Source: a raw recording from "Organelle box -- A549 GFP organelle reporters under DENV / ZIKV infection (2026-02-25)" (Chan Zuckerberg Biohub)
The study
Live A549 human lung adenocarcinoma cells, each well carrying one GFP-tagged organelle marker, were imaged in 3D every 6 h on a spinning-disk confocal in two uninfected wells, a Dengue-virus well and a Zika-virus well. Virus dose is not given; filming began a few hours after virus was added to the infected wells.

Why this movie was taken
It is one of 17 uninfected control fields (wells A3 and B3) for the NCLN marker, to be compared with Dengue (9 fields, C3) and Zika (8 fields, D3). This field is from well B3. Left: GFP-tagged NCLN, a marker for endoplasmic reticulum, as a maximum projection that may not span the whole cell depth, gamma 0.7, fixed contrast; the brightest parts can saturate. Right: label-free phase of the same field, one plane. Scale 0.352 µm per pixel. There are only 4 frames, at 0, 6, 12 and 18 h after the first, so cells can move, divide or detach unseen between them. No correction for bleaching, drift or focus was added. Fields of one well may overlap and are not independent replicates. The field was not chosen for what it shows.

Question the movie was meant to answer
Without added virus, do the ER reporter's brightness and distribution, and the cells' number, shape and arrangement, change over 18 h, and if so how?

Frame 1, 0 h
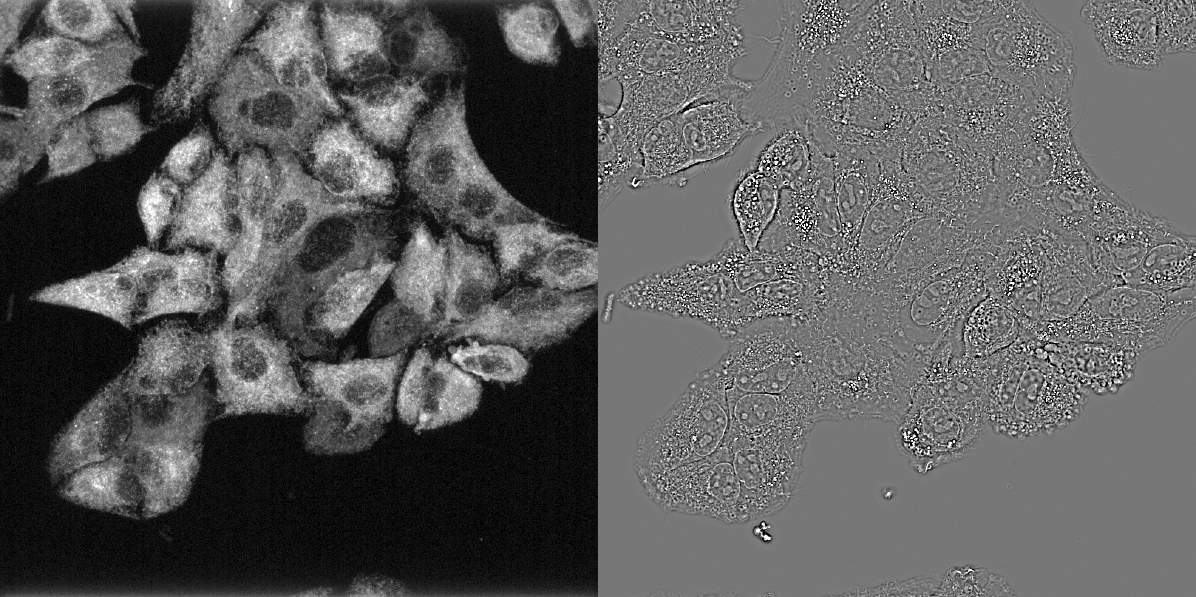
These are A549 cells, an epithelial line that spreads on the substrate and grows as cohesive islands. Their endoplasmic reticulum, continuous with the nuclear envelope, makes, folds and exports membrane and secreted proteins. GFP reports NCLN (nicalin), an ER membrane protein; other work places it with NOMO and TMEM147 in a translocon-associated complex that helps build multipass membrane proteins. Dengue and Zika viruses remodel ER membrane into replication sites, so this well must show how much the ER and the cell sheet change without added virus.

At the start, the cells form an irregular, subconfluent island with free edges facing bare substrate. NCLN fills the cytoplasm and leaves nuclei dark, as expected for ER, and in many cells it thins into a lacy fringe toward the border. Individual tubules are not resolved in this projection. Signal differs strongly between neighbours: compact, probably thicker cells are bright, whereas a broad cell with a very large nucleus in the island's middle is dim. Thickness and expression could both contribute. Phase shows intact nuclei with nucleoli and many cytoplasmic granules, possibly lipid droplets or lysosome-related vesicles. Most cells are well spread and look healthy, so ER heterogeneity exists here without added virus.

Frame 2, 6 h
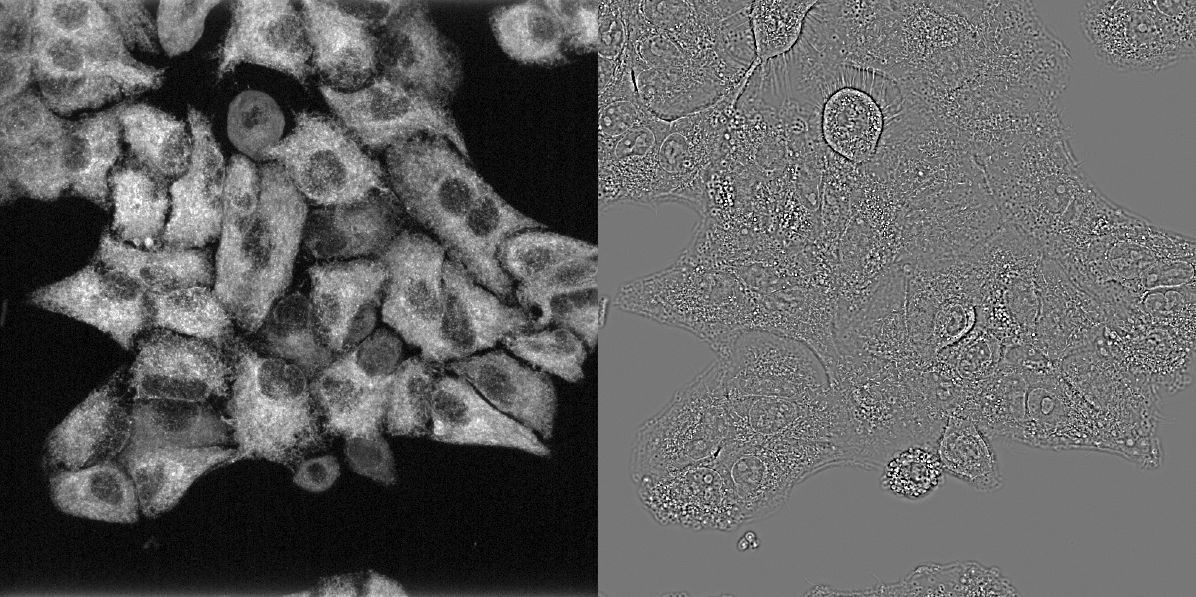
The cells are spreading and joining into a larger sheet, while at least one near the upper edge has probably entered mitosis. Cells now span the bare gap that separated the main island from its upper-left neighbours, and covered area has grown from about 57 to 65% of the field. Spreading and migration probably did this, possibly helped by division. The broad, dim cell with the large nucleus is gone, and two smaller dim cells lie near its place. They could be its daughters, but six unseen hours leave reshaping or neighbour exchange possible.

Near the upper edge, where a broad, rather dim cell lay flat at 0 h, a cell about 20 µm across has rounded up inside newly bared substrate, tethered by fine retraction fibres. Its NCLN is smoother than in most spread neighbours and leaves only a jagged dark zone, about 9 by 7 µm, with no smooth nuclear outline. In mitotic cells ER is kept out of the chromosome and spindle region (PMC9066052), so mitosis is the likeliest reading, although DNA is not labelled. A second cell at the field's top edge has also drawn in, leaving retraction fibres; this could be early rounding or simple retraction. A small, granular rounded cell at the lower edge could be stressed or loosely attached.

Elsewhere NCLN still fills the cytoplasm around dark nuclei, with no consistent brightening or perinuclear clustering. Cell shape and contacts therefore change substantially without added virus.

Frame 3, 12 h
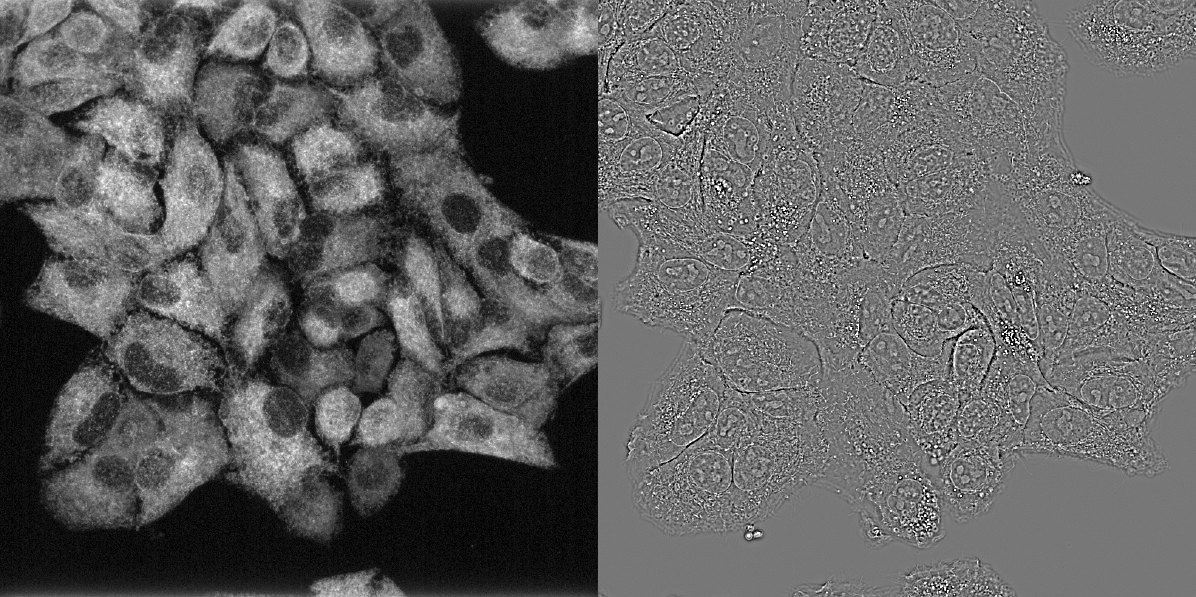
The island is filling in from within, probably by both division and spreading. Where the rounded cell stood at 6 h, two flattened cells now lie side by side, both with similarly dim NCLN. This supports mitotic rounding over detachment, although the division itself went unseen. A brighter cell just below that site has likewise been replaced by a close pair of compact cells separated by a straight border, another plausible division. Near the lower edge, two compact, smooth-outlined cells also sit side by side; they look thick enough for NCLN to cover their nuclei in projection, as a recently divided pair might.

Neighbours have covered most of the bare substrate around the former rounded cell, so the upper cells now join the main sheet. At the lower edge, the small granular cell has flattened and kept a visible nucleus, making poor attachment more likely than death.

NCLN dims slightly almost everywhere, by about 10% on average, while covered area grows by a similar fraction and the field's total signal hardly changes. Cells spreading thinner could explain this, though focus or bleaching could contribute. Against that trend, several crowded cells are locally bright, probably because they are thicker. NCLN still surrounds dark nuclei in most cells and fades toward cell borders, without ER clustering. The sheet has thus changed more than its ER organisation.

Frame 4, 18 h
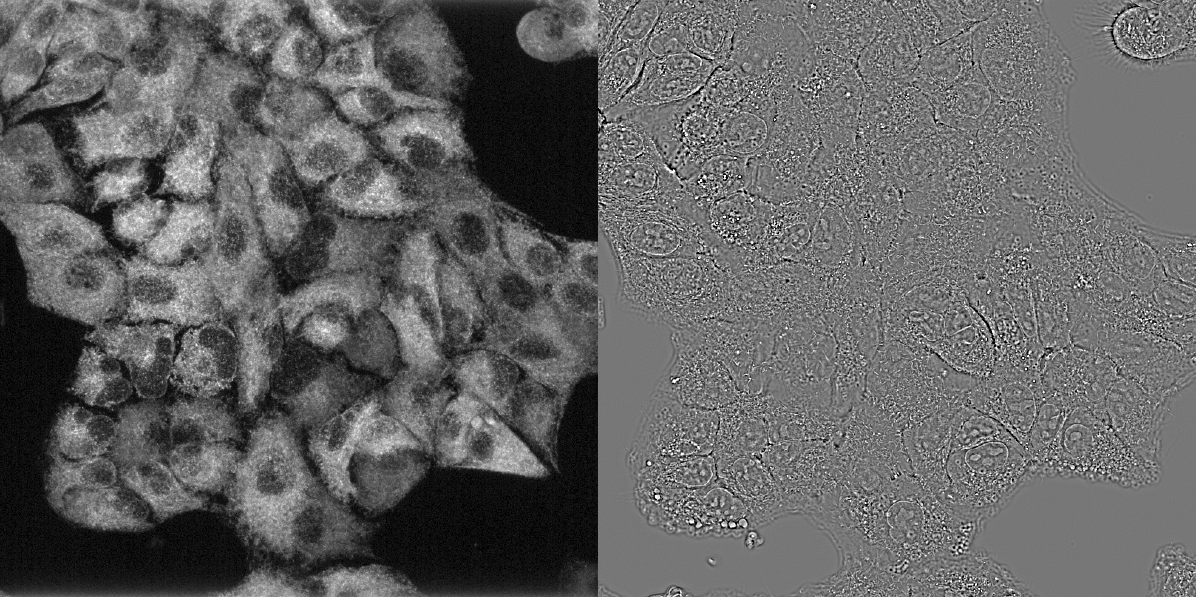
The cells are still increasing in number within the sheet, most clearly at the lower left. The roughly six cells there at 12 h have been replaced by about ten smaller ones, including at the site of the cell with the large kidney-shaped nucleus. Several divisions within six hours are the likeliest main cause, though neighbours may also have moved in, and the unseen interval prevents lineage tracing.

Several of these smaller cells have lobed or apparently multipart dark regions, with NCLN concentrated in the indentations. Three such cells lie about where the kidney-nucleus cell was, more than one ordinary division would give. A three-way division, or daughters of two neighbouring cells settling together, could account for that. Uneven nuclear reassembly after an abnormal mitosis could produce the lobes, but folded nuclei or vacuoles are possible. Such shapes therefore occur without added virus.

The upper-right cell, spread with a clear nucleus at 12 h, has rounded up with radiating retraction fibres. It now shows only ragged dark patches within its NCLN, again fitting mitosis. Along the lower edge, cells have spread to close much of the gap to their neighbour below.

NCLN still fills cytoplasm around dark nuclei, with no further field-wide brightness shift after the slight dimming at 12 h. Local bright patches mostly accompany compact shape, so crowding, spreading and probable division, rather than a shared ER reorganisation, best explain the changes.

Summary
A549 cells build an epithelial sheet by spreading, keeping contact with neighbours and dividing, while each keeps an ER continuous with its nuclear envelope. At 0 h they form an irregular, subconfluent island, with NCLN filling the cytoplasm around dark nuclei and differing strongly between neighbours. By 6 h cells have bridged the gap to the upper-left group, and one has rounded up on retraction fibres with smooth NCLN that leaves a jagged dark zone instead of a nucleus, as expected in mitosis. By 12 h two flattened, similarly dim cells occupy its place, supporting an unseen division, neighbours have covered most of the bare substrate around it, and NCLN is about 10% dimmer across the field. By 18 h smaller cells crowd the lower left, the lower edge has largely closed toward its neighbour below, and the upper-right cell has rounded up, another likely mitosis. Division and spreading probably drive this filling-in. Throughout, most cells keep the same broad ER layout, so growth and rearrangement proceed without a visible shared ER reorganisation.

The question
This movie answers it partly. The cells' shape and arrangement clearly change without added virus: groups join between 0 and 6 h, the sheet becomes more crowded by 12 and 18 h, and covered area grows from about 57 to 76% of the field. Cell number rises, by eye from roughly 45–50 to 65–70, most clearly at the lower left between 12 and 18 h; overlap and migration across the field edge prevent an exact count. Mean NCLN brightness in covered area rises slightly by 6 h, falls about 12% between 6 and 12 h, then holds, ending about 7% below the start. Three other uninfected fields end about 3–15% lower, so a small decline is ordinary here. Spreading, bleaching, focus and expression are not separated as its cause. Compact bright ER patches do not increase consistently, whereas they do in a Zika field filmed the same way, so a change of that size would have shown. The projection cannot reveal fine ER rearrangements, and one field cannot represent the well.

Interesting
1. Several lower-left cells at 18 h have lobed or multipart dark regions with NCLN in the indentations, three of them about where one large cell with a kidney-shaped nucleus lay at 12 h. A three-way or otherwise abnormal mitosis, two neighbouring ordinary divisions with folded nuclei, or vacuoles could explain them. The shapes are clear, their cause uncertain. A DNA dye, lamin staining and frequent imaging would distinguish these.

2. Dim and bright cells coexist throughout. The probable daughters at 12 h are both dim, like each other, like the rounded cell at 6 h and like the flat cell at that site at 0 h. Reporter level might be inherited through division, but similar thickness could also match them. Confidence is low. Tracking lineages every few minutes and normalising NCLN to a cytoplasmic volume marker would test this.

3. Near the island's centre at 12 and 18 h, cells appear nested, with a curved neighbour wrapping around others. Overlap in the projection or crowding is likeliest; cell-in-cell engulfment (entosis), which mitotic rounding can trigger in some human cancer lines (PMC5505699), is a speculative alternative. Full-depth stacks with membrane and lysosome markers would show whether one cell is enclosed.

